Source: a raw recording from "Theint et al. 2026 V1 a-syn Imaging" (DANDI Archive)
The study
Thy1-jRGECO1a mice were injected in primary visual cortex (V1) with alpha-synuclein pre-formed fibrils, which seed aggregates like those of Lewy body dementias, or with a control solution. They were then imaged awake through a cranial window over the following months.

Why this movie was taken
It is one of many recordings collected to measure spontaneous and visually evoked activity. This one shows mouse 973, head-fixed before a black screen with no visual stimulus, 6 months after injection; the file does not say which injection it received. The field is in upper layers of V1. jRGECO1a brightens in neurons and their processes when they fire; it does not report aggregates. Left: fluorescence. Right: rise above baseline (dF/F, 0 to +60%) in the same field; faint flickering grain is photon noise. The baseline is each pixel's 30th percentile in this clip. The clip is a 59.6 s excerpt of a longer recording, 150 frames 0.4 s apart, each averaging four raw frames, so fast events are blurred. Pixels are 1.1 µm. Frames were aligned sideways (shifts up to 10 raw px), but motion in depth and bleaching are uncorrected. Nobody chose the clip for its content; it may be uneventful.

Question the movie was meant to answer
Which cells or processes in this field are active without visual stimulation, when, and how often?

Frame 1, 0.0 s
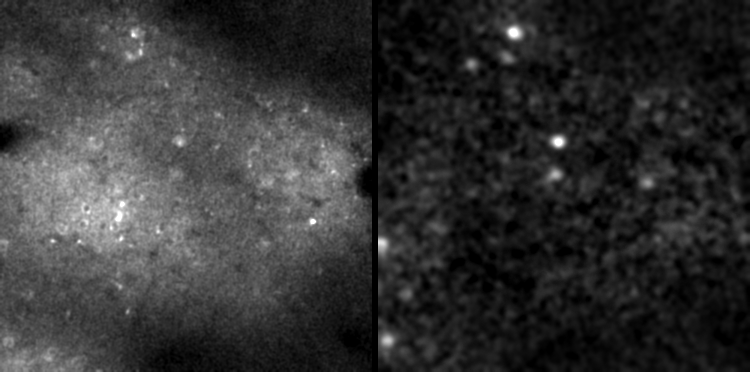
These are excitatory neurons of upper-layer V1 in an awake mouse, mostly pyramidal cells given the Thy1 promoter [PMC6181368]. Each spike opens voltage-gated calcium channels, calcium enters, and jRGECO1a brightens, then fades as calcium is pumped out. In V1 of Thy1-jRGECO1a lines the signal halves within about 0.1-0.2 s after a response [PMC6181368], so one or two frames here can hold a whole decay, and bursts show far better than single spikes. With only a black screen in view, firing should come mainly from recurrent cortical input, thalamic drive and behavioural state. In other work alpha-synuclein fibrils raised spontaneous activity and synchrony in somatosensory cortex [PMC8643497], but this animal's injection is unknown, so its activity cannot be assigned to either condition.

At the start the network is sparsely active. A handful of separate, roughly soma-sized spots are well above baseline, two strongly in the upper and central field and others more weakly, while most tissue stays near its floor. The central spot coincides with a rounded body in the fluorescence view, probably a cell body caught during or just after a burst. The brightest resting structures, including a left-hand cluster and a compact spot at right, show no comparable rise: high resting signal probably reflects jRGECO1a stuck in lysosomes, a known trait of this indicator [PMC4846379], rather than firing. The diffuse glow is probably neuropil, and the dark areas probably vessels or their shadows.

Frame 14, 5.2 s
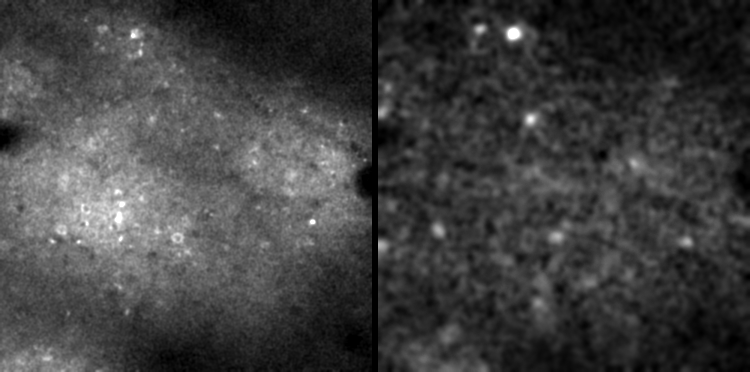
The network fires as brief, mostly asynchronous bursts that move among scattered neurons, with no field-wide synchronous event among cell bodies. The central neuron fades within 0.8 s, is active again from 2.0 to 4.0 s with its strongest rises at 2.0 and 3.2 s, and is gone by 4.8 s, which suggests repeated bursts with calcium only partly cleared between them. A neuron beside the left-hand cluster is strongly active at 1.6 s but back near baseline by 2.4 s, and one right of centre rises at 1.2-1.6 s and stays raised to 3.2 s. At 5.2 s another cell lights up as a ring around a dark centre, as expected when jRGECO1a fills cytoplasm but not the nucleus. It rises about 20 points of dF/F above the neuropil around it, so this is probably a firing cell body.

The upper neuron dims, then rises strongly again from 4.4 s; it lies next to a bright resting structure that stays steady, so the change belongs to the neuron.

The diffuse signal dips at 2.4 s and reaches its highest level so far at 5.2 s. Small bright resting structures hold their contrast meanwhile, so this is probably a real rise of calcium in the neuropil, perhaps from shared input tied to arousal.

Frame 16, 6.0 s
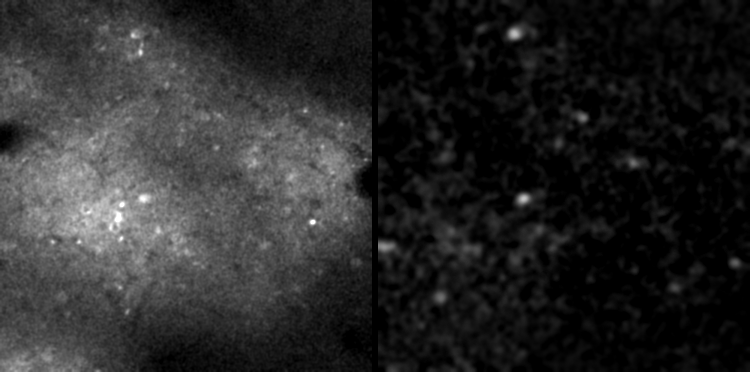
The neuropil loses calcium across most of the field, probably because the shared synaptic and axonal input that lifted it is waning: the diffuse signal falls about 10% between 5.6 and 6.0 s. The small bright resting structures lose only about a tenth of their contrast here, so the animal may have moved slightly. A shift large enough to remove whole neurons is unlikely, because cell bodies about 10 µm across change little over a few microns in depth, while small structures change a lot [PMC7318612]. The ringed cell of 5.2 s loses its activity signal, but its ring remains faintly visible, as expected when calcium clears from a cell that is still in the plane. jRGECO1a is dim at rest, so a quiet cell body nearly merges with the neuropil. A cell at the left edge of the cluster, raised until 5.6 s, also returns to near baseline.

A compact neuron beside the left-hand cluster is strongly raised at 6.0 s. It is the cell that fired at 1.6 s, so this is probably its second burst. The upper neuron stays strong through 5.6 s, then weakens, while a fainter one right of centre is raised from 5.2 to 6.0 s. No synchronous burst of cell bodies is visible.

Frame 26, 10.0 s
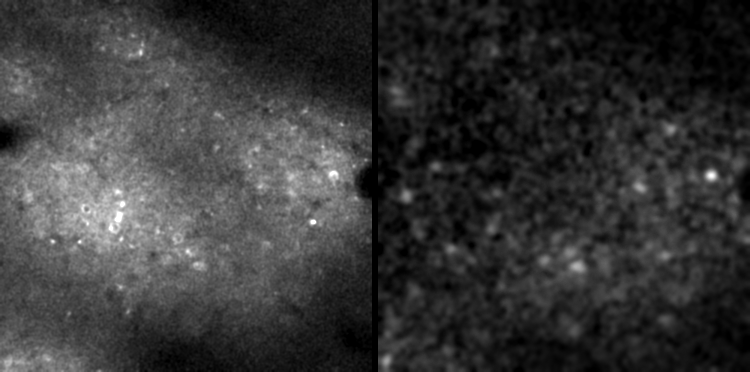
Neurons keep firing brief, separate bursts on a neuropil signal that rises and falls in waves. Many cells are raised together at 7.6 s, the strongest directly above the ringed cell below centre, and the neuropil is broadly raised from 7.2 s. By 8.0 s nearly the whole field has dropped to its floor, more than 10% dimmer. The bright resting structures keep full contrast at that moment, so the neuropil has probably lost calcium rather than left the plane, and it recovers by 10.0 s.

The ringed cell below centre shows small separate rises at 6.8, 7.6 and 8.8 s, and its outline strengthens and fades with them. The neuron beside the left-hand cluster, strong at 6.0 and 6.4 s, is near baseline by 6.8 s, a decay well within the speed of calcium clearance.

A cell beside the right-hand vessel jumps at 9.2 s, keeps about half its signal at 9.6 s and fades by 10.0 s, the abrupt rise and graded fall of a single burst. A nearby ringed cell, faintly outlined already at 8.4 s, is raised at 8.8 s, dips, and climbs from 9.6 to 10.0 s, consistent with calcium entry during repeated firing. There are more raised cells here than in the first seconds of quiet neuropil, but they do not peak in step.

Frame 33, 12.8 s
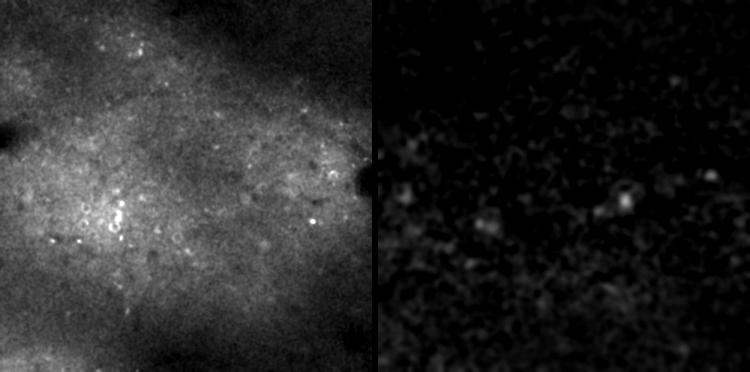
A neuron beside the right-hand vessel, the ringed firing candidate from the last note, is the most active cell here. It is above baseline at 10.0 s, nearly absent at 10.4 and 10.8 s with its faint ring still in place, back at 11.2 s and very bright through 12.4 s, as expected if a sustained burst of more than a second loads it with calcium. By 12.8 s it is only weakly raised. A fall of that size in 0.4 s suits this indicator, which halves in about 0.1-0.2 s in V1 of Thy1-jRGECO1a mice [PMC6181368], so the burst has probably ended and calcium is being cleared. The ring stays visible throughout, which places the cell in the plane the whole time.

Right of centre, another cell-sized spot is raised at both 12.4 and 12.8 s while its surroundings dim, probably a modest burst.

The diffuse signal peaks around 10.4 s, then sinks almost to the floor by 12.8 s, probably because shared neuropil drive wanes. Activity is high across scattered cells near the diffuse peak and low at its end, but no synchronous burst of cell bodies appears.

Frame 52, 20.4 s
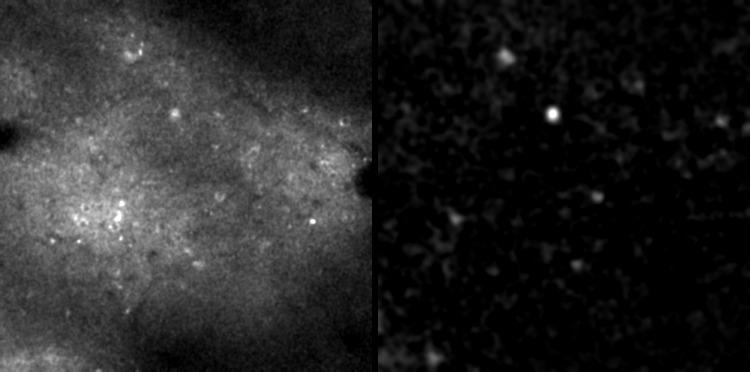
One ringed neuron beside the left-hand cluster fires three separate brief bursts. It is strongly raised at 14.8-15.2 s, near baseline by 15.6 s, modestly raised at 16.8 s, and strongly raised again at 18.4 s, each time dropping within a frame or two while a faint outline stays in place. Rapid calcium clearance from a cell that remains in the plane explains this, and its outline is brightest exactly when calcium is high. A neuron just above the cluster also bursts at 13.2 s and fades by 14.4 s.

The brightest event is in a compact, filled spot in the upper centre. It was weakly raised at 14.0 and 15.2 s, then quiet until it climbs at 19.6 s and reaches its peak at 20.0-20.4 s, a rise its surroundings do not share. A strong burst would do this, in a cell body or perhaps a dendrite cut across.

A neuron just below the upper neuron, about 25 µm from it, is raised at both 15.2 and 20.4 s, and the one beside the right-hand vessel again at 19.2 s, so single cells fire repeatedly within seconds.

The diffuse signal is broadly raised around 17.6 s without synchronous bursting of cell bodies, probably shared neuropil input.

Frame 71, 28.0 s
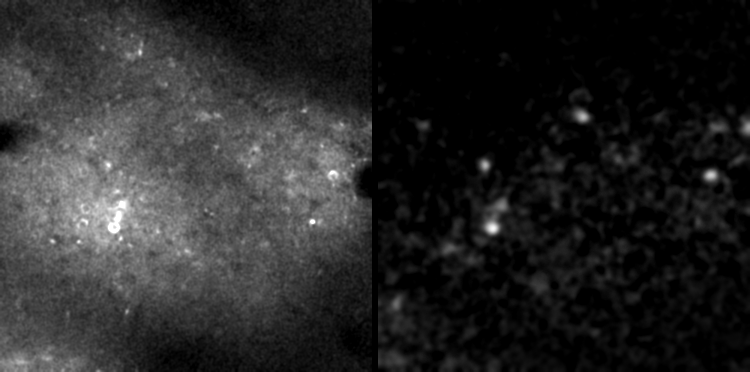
Several neurons are raised together at 28.0 s. A ringed cell beside the left-hand cluster, a ringed cell beside the right-hand vessel, a spot in the upper centre and a small site above the cluster are all bright, having been weak or at baseline at 26.8 s. Shared excitatory input could recruit them, but a group of this size is within what independent firing would give by chance. Their outlines sharpen because calcium lifts a cytoplasm that is dim at rest.

The bright upper-centre cell of 20.4 s fades in steps and is gone by 21.6 s, its body merging with the neuropil, a graded fall that fits calcium clearance. As it fades, the neuron just below the upper neuron peaks at 20.8 s, then fires again at 22.8 s and around 25.2 s. A neuron right of centre gives the strongest burst of the interval, rising at 22.0 s, peaking at 22.4 s and nearly gone by 23.2 s. The small site above the cluster is raised at 23.2, 25.6 and 28.0 s.

From 23.6 to 24.4 s nearly all activity signal is at its floor, yet another ringed cell in the left-hand cluster stays clearly outlined and the bright resting structures keep their contrast: the plane is unchanged and the neuropil is truly at a low point.

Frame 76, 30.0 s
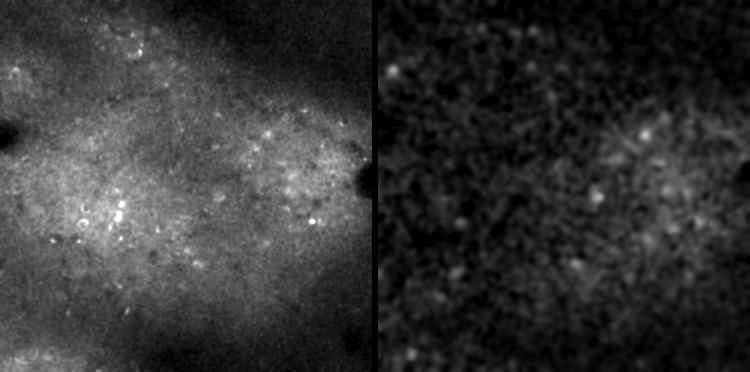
A neuron right of centre fires the strongest burst of this interval. It is near baseline at 28.4 s, jumps to full brightness at 28.8 s, stays there through 29.6 s and is about half as bright by 30.0 s. That abrupt rise, plateau and graded fall fit calcium entry during nearly a second of firing, then clearance. Its body appears and fades in the fluorescence view in step with this, as expected of an indicator that is dim at rest. The same cell fired at 22.0-22.8 s.

A neighbour about 45 µm away is raised with it from 28.8 s and peaks at 29.2 s, a second neighbour joins at 29.2 s, and another below follows at 29.6 s. Local recurrent excitation could recruit such a group, but they start at different times, and one such coincidence is weak evidence.

The 28.0 s group does not act as a unit: the ringed cell beside the left-hand cluster loses most of its signal by 28.4 s, while the right-hand vessel cell stays bright until 28.8 s. By 30.0 s most discrete spots have faded, while right-hand neuropil is diffusely raised. The fixed bright structures keep their contrast, so this is probably synaptic input to that region.

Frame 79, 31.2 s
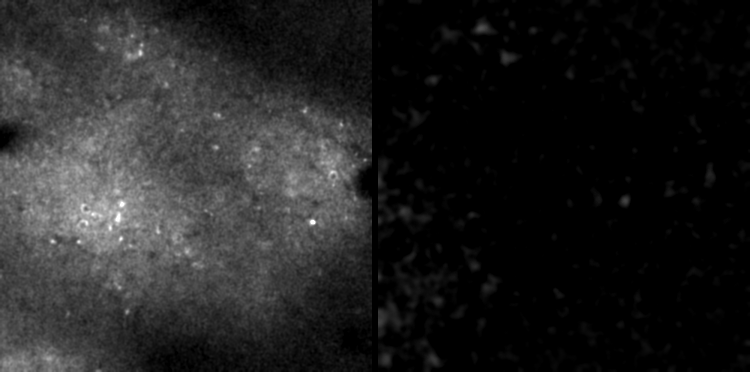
The right-hand neuropil rise collapses, leaving most of the field at its floor by 31.2 s. Waning shared synaptic input probably does this, since the fixed bright structures stay as sharp as before in every part of the field. As that tissue dims, the neuron beside the right-hand vessel stands out as a faint ring and is barely above baseline. It is a quiet cell in the plane, more visible because the neuropil around it has dimmed, which shows that a clear outline alone is not evidence of firing.

A ringed neuron beside the left-hand cluster fires the clearest burst. It is faintly outlined at 30.4 s with little activity signal, strongly raised at 30.8 s, and near baseline at 31.2 s. A brief burst followed by clearance within one frame fits this fast indicator, and this cell has behaved the same way before, at 15.2 and 18.4 s.

The neuron right of centre continues fading through 30.4 s and is indistinct by 30.8 s, the tail of its burst. No synchronous burst of cell bodies appears.

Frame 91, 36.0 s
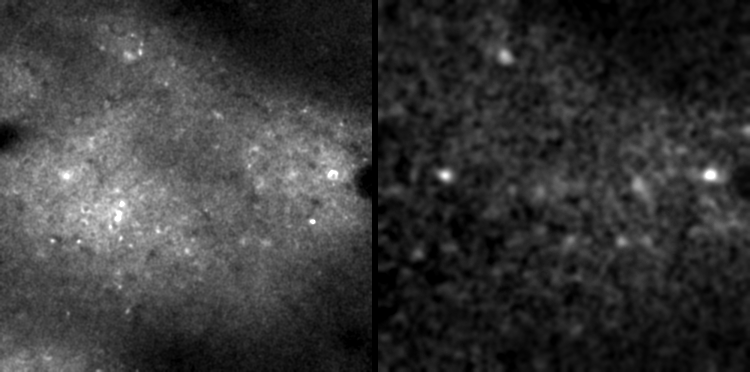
A neuron just right of the left-hand cluster fires a sustained burst. Near baseline at 32.0 s, it is very bright from 32.8 to 33.6 s, weaker at 34.0 and 34.4 s and gone by 34.8 s. It stays bright as the surrounding diffuse signal sinks at 33.6 s, so calcium entry and then clearance fit well. An adjacent cell rises with it at 32.8 s but has mostly faded by 33.6 s, perhaps after fewer spikes. A second neighbour, about 25 µm away toward the cluster, bursts alone at 34.0 s, as the first is fading. It is the cell that fired at 1.6 and 6.0 s, so these two adjacent neurons fire in sequence rather than together.

At 36.0 s the neuron beside the right-hand vessel is strongly raised. Its ring was visible but almost inactive at 31.2 s, so focus does not explain this rise; it has fired. A cell above the left-hand cluster and the one just below the upper neuron are raised too, as the neuropil rises across the field, which suggests, but does not prove, shared input. The cluster's rings look weaker mainly because the neuropil around them is brighter.

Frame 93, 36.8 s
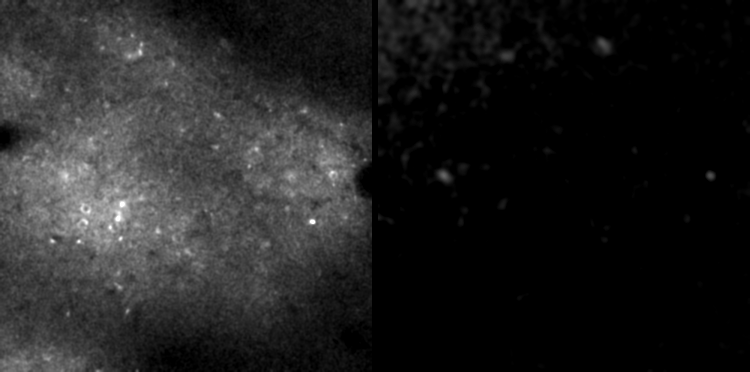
Two neurons, one above the left-hand cluster and one beside the right-hand vessel, probably both fire at about the same time. Both stay strongly raised at 36.4 s, each more so than at 36.0 s, although the diffuse signal around them is already sinking. That is better explained by calcium still entering these cells than by a general brightening. Two cells, seen once, cannot show that they share an input.

Their steep fall by 36.8 s is what fast clearance predicts once firing stops: each keeps roughly a third of its signal, the vessel cell with a faint ring and the left cell as a small remnant. The diffuse signal drops first in the lower field, then nearly everywhere except the upper left. The fixed bright structures are at least as sharp as before in all parts of the field, so this uneven loss is probably neuropil activity dying away region by region rather than the tissue tilting.

The neuron just below the upper neuron fades steadily. A spot in the upper centre emerges at 36.4 s and persists as the field darkens, a modest burst.

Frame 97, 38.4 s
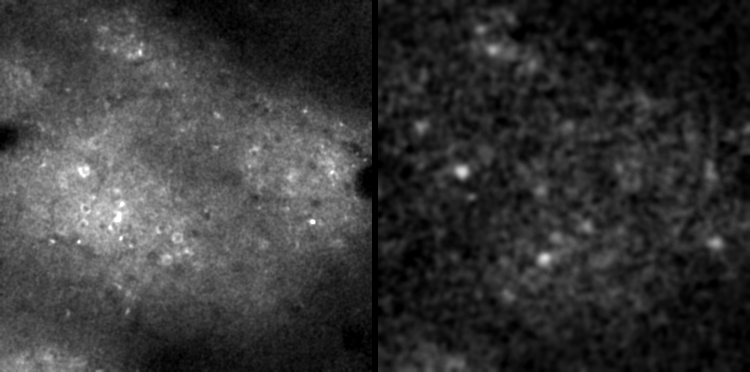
A neuron below and right of the left-hand cluster fires two bursts close together. It is raised together with a neighbour at 37.2 and 37.6 s, and stands out at 37.6 s even as the diffuse signal falls to its floor, so both cells probably carry calcium from a small burst. It is nearly back to baseline at 38.0 s and returns more strongly at 38.4 s, while its neighbour does not. A nearby ringed cell brightens slightly at the same time and the neuropil rises, so some of the drive may be shared, but the second burst belongs to this one neuron.

Just above the cluster, a ringed neuron brightens abruptly at 38.4 s. It lies about 20 µm from the cell that faded by 36.8 s and is not the same; it is the cell that burst at 13.2 s. Onset within one frame, with its centre still dark, fits calcium entry at the start of a burst.

The neuron beside the right-hand vessel fires again, raised at 38.0 s and weaker by 38.4 s, only about 1.5 s after its last burst. A spot at the cluster's lower edge appears only at 37.6 s and cannot be counted. The upper-centre spot has gone by 38.0 s.

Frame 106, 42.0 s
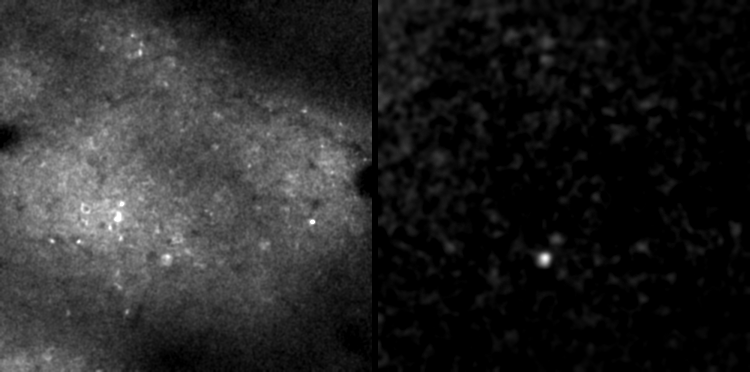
The network goes through one of its busier stretches. Around 40.4-41.2 s many scattered cells are raised, including the upper neuron, the neuron beside the left-hand cluster that fired at 34.0 s, the one right of centre and the ringed cell that burst at 30.8 s, while the neuropil is also broadly raised. Their peaks differ by a frame or more, so this looks like a shared upswing of excitability rather than a synchronous burst.

The neuron below and right of the cluster, raised at 38.4-38.8 s, is weak from 39.2 to 40.4 s, then fires again from 41.2 s and is strongest at 42.0 s, while nearly all the neuropil around it sinks to its floor. Calcium entry in this one cell fits that contrast; a neighbour is faintly raised with it.

The ringed neuron above the cluster stays strongly raised to 39.2 s but is weak by 39.6 s, a burst of about a second followed by clearance. Its ring fills in at 38.8-39.2 s and reappears at 39.6 s, so the filling follows calcium: bright cytoplasm above and below the nucleus probably spills into the image. A ringed cell at the upper edge of the cluster stays outlined and apparently quiet.

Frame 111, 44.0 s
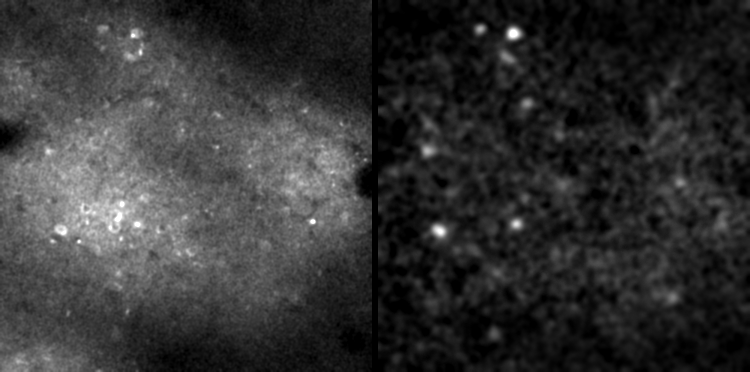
The neuron below and right of the left-hand cluster ends its burst here: its signal weakens at 42.4 s and is gone by 42.8 s, a graded fall that fits calcium clearance. The surrounding neuropil also drops to one of its lowest levels, and the quiet cell body merges into it.

The field then stays quiet until 43.6 s, apart from a few weak spots and a pair of cells below the right-hand vessel at 43.2 s, only one of which remains clear at 43.6 s. At 43.6 s three neighbouring cells of the upper group rise strongly, the upper neuron among them, two having been faintly raised at 43.2 s, and the neuropil rises everywhere at once. The bright resting structures do not sharpen as this happens, so the tissue has not simply returned to focus. Shared excitatory input that ends a quiet spell of about a second is the likelier cause, though three cells once cannot prove it.

By 44.0 s the lower of the three has dimmed while the upper neuron persists, so the group does not stay together. A ringed neuron left of the cluster and a filled one to its right appear abruptly with little further diffuse rise, and both are probably starting bursts.

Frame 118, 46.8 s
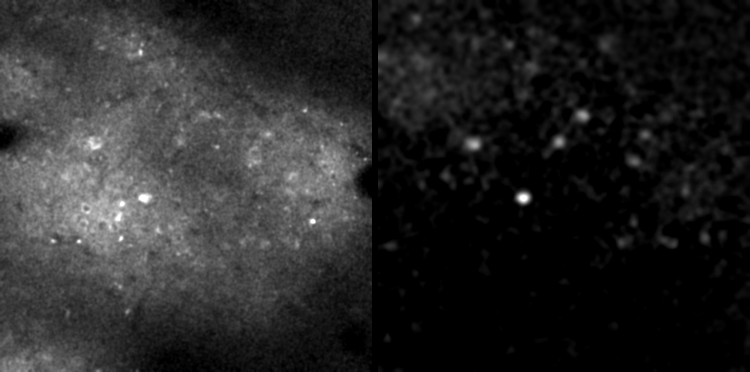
The neuron beside the left-hand cluster, the one that fired at 34.0 and 40.4 s, fires two bursts. It is raised at 44.8-45.2 s, weak at 45.6 s and nearly absent at 46.0 s, then becomes the brightest cell in the field at 46.4 s and stays so at 46.8 s. The diffuse signal around it is meanwhile at its floor, so calcium is entering this one cell. It is not the filled cell of 44.0 s, which lay lower.

The upper neuron stays strong through 44.8 s, then fades stepwise to baseline by 46.4 s with its bright resting neighbour still in place, the slow tail of a burst lasting about two seconds.

The ringed neuron left of the cluster, which appeared at 44.0 s, is raised again at 45.2 s, when a cell near the right-hand vessel also peaks. The central neuron, quiet for most of the movie since its early bursts, fires again at 46.0-46.8 s. Other scattered cells rise between 46.0 and 46.4 s, but not in step: one above the cluster fades as another appears nearby. The diffuse signal survives mainly in the upper field, probably regional neuropil activity, since the fixed structures there and below keep their contrast.

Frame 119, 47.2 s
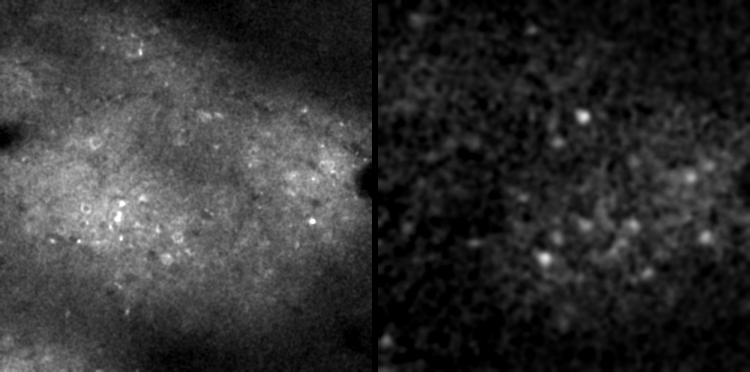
The neuron beside the left-hand cluster, the brightest cell at 46.8 s, falls to about a quarter of its signal in 0.4 s, and its body shrinks to a faint spot. Fast clearance after firing stops can do this: in V1 of Thy1-jRGECO1a lines the signal halves in 0.1-0.2 s [PMC6181368]. The bright resting structures beside it do not change, so it has most likely stayed in the plane.

The diffuse signal rises from its floor in the lower and right-hand field while sinking at upper left. Neuropil activity has probably moved from one region to the other, because the fixed bright structures show no matching change in either. Several scattered neurons come up with it, the strongest below and right of the cluster, a cell that has burst before, and a nearby ringed cell rises modestly. A shared input to this region could recruit them, but one frame cannot show it.

The upper-centre neuron is also firing: already raised from 46.0 s, it strengthens here, while the central neuron below it fades. The neuron above the cluster loses most of its signal but keeps a ring, consistent with clearance.

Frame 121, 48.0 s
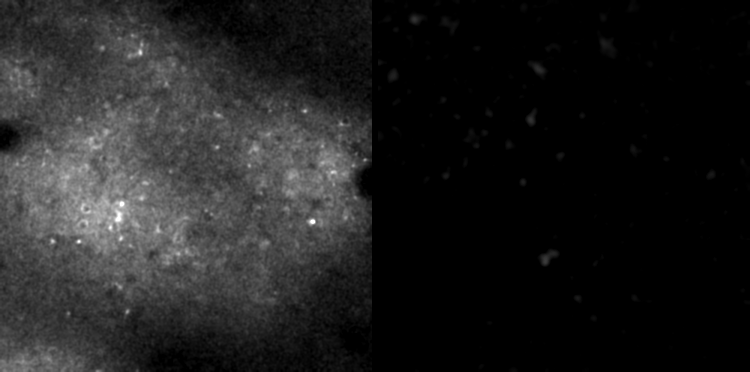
The neuron below and right of the left-hand cluster is at the peak of its burst. It stays strongly raised at 47.6 s while the neuropil around it and most of the cells that rose with it weaken, so it carries calcium from its own firing. By 48.0 s only a weak remnant is left, in line with rapid clearance. The ring of the neighbouring cell fades with it as its own small rise ends.

The upper-centre neuron, at its strongest at 47.2 s, is near baseline by 47.6 s and its body merges into the neuropil. A climb over more than a second followed by a fast fall is the course of a burst. A different cell to its left is bright at 47.6 s and only weakly raised at 48.0 s, probably a brief burst.

The diffuse signal moves toward the upper field, then collapses almost everywhere by 48.0 s, to more than 10% below its usual level, as two rings in the cluster stand out without activity signal. The bright resting structures are slightly sharper than average at that moment, so the tissue is in focus and synaptic input to the neuropil is probably waning. Display of only rises above baseline hides any weak firing that remains, so the dark field does not prove a silent network.

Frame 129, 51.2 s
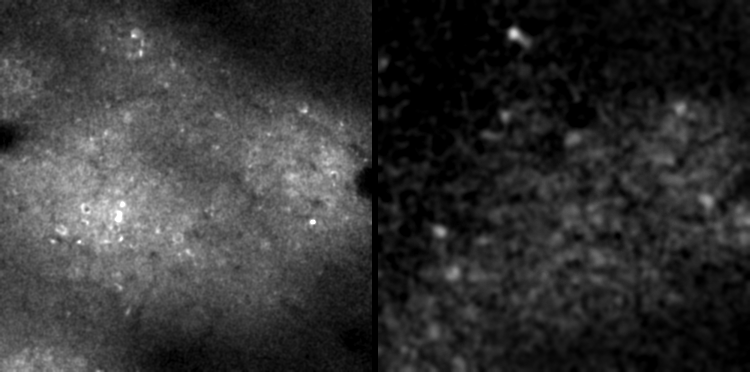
A neuron just left of the left-hand cluster fires the clearest burst. Nearly absent at 48.4 s, it is rising at 48.8 s, strongly raised by 49.2 s and stays so through 50.0 s, even as the diffuse signal dips at 49.6 s, so it holds calcium from about a second of firing. By 50.4 s only a fifth of its signal is left, and by 50.8 s its body merges into the neuropil, as rapid clearance predicts. It returns weaker and ringed at 51.2 s, probably a second, smaller burst; it also fired more than once around 44-45 s.

A cell below the neuron beside the right-hand vessel is raised at 50.8 and 51.2 s. The upper neuron is raised at 50.0 s, weaker at 50.4-50.8 s and strong again at 51.2 s, two bursts about a second apart. A ringed cell below and right of the cluster is well outlined at 50.8 s with only modest signal.

The diffuse signal recovers from its floor, mainly in lower and right-hand tissue while the upper left stays low. The fixed bright structures show no matching difference between these regions, so this is probably regional neuropil input rather than tilt. No synchronous burst of cell bodies appears.

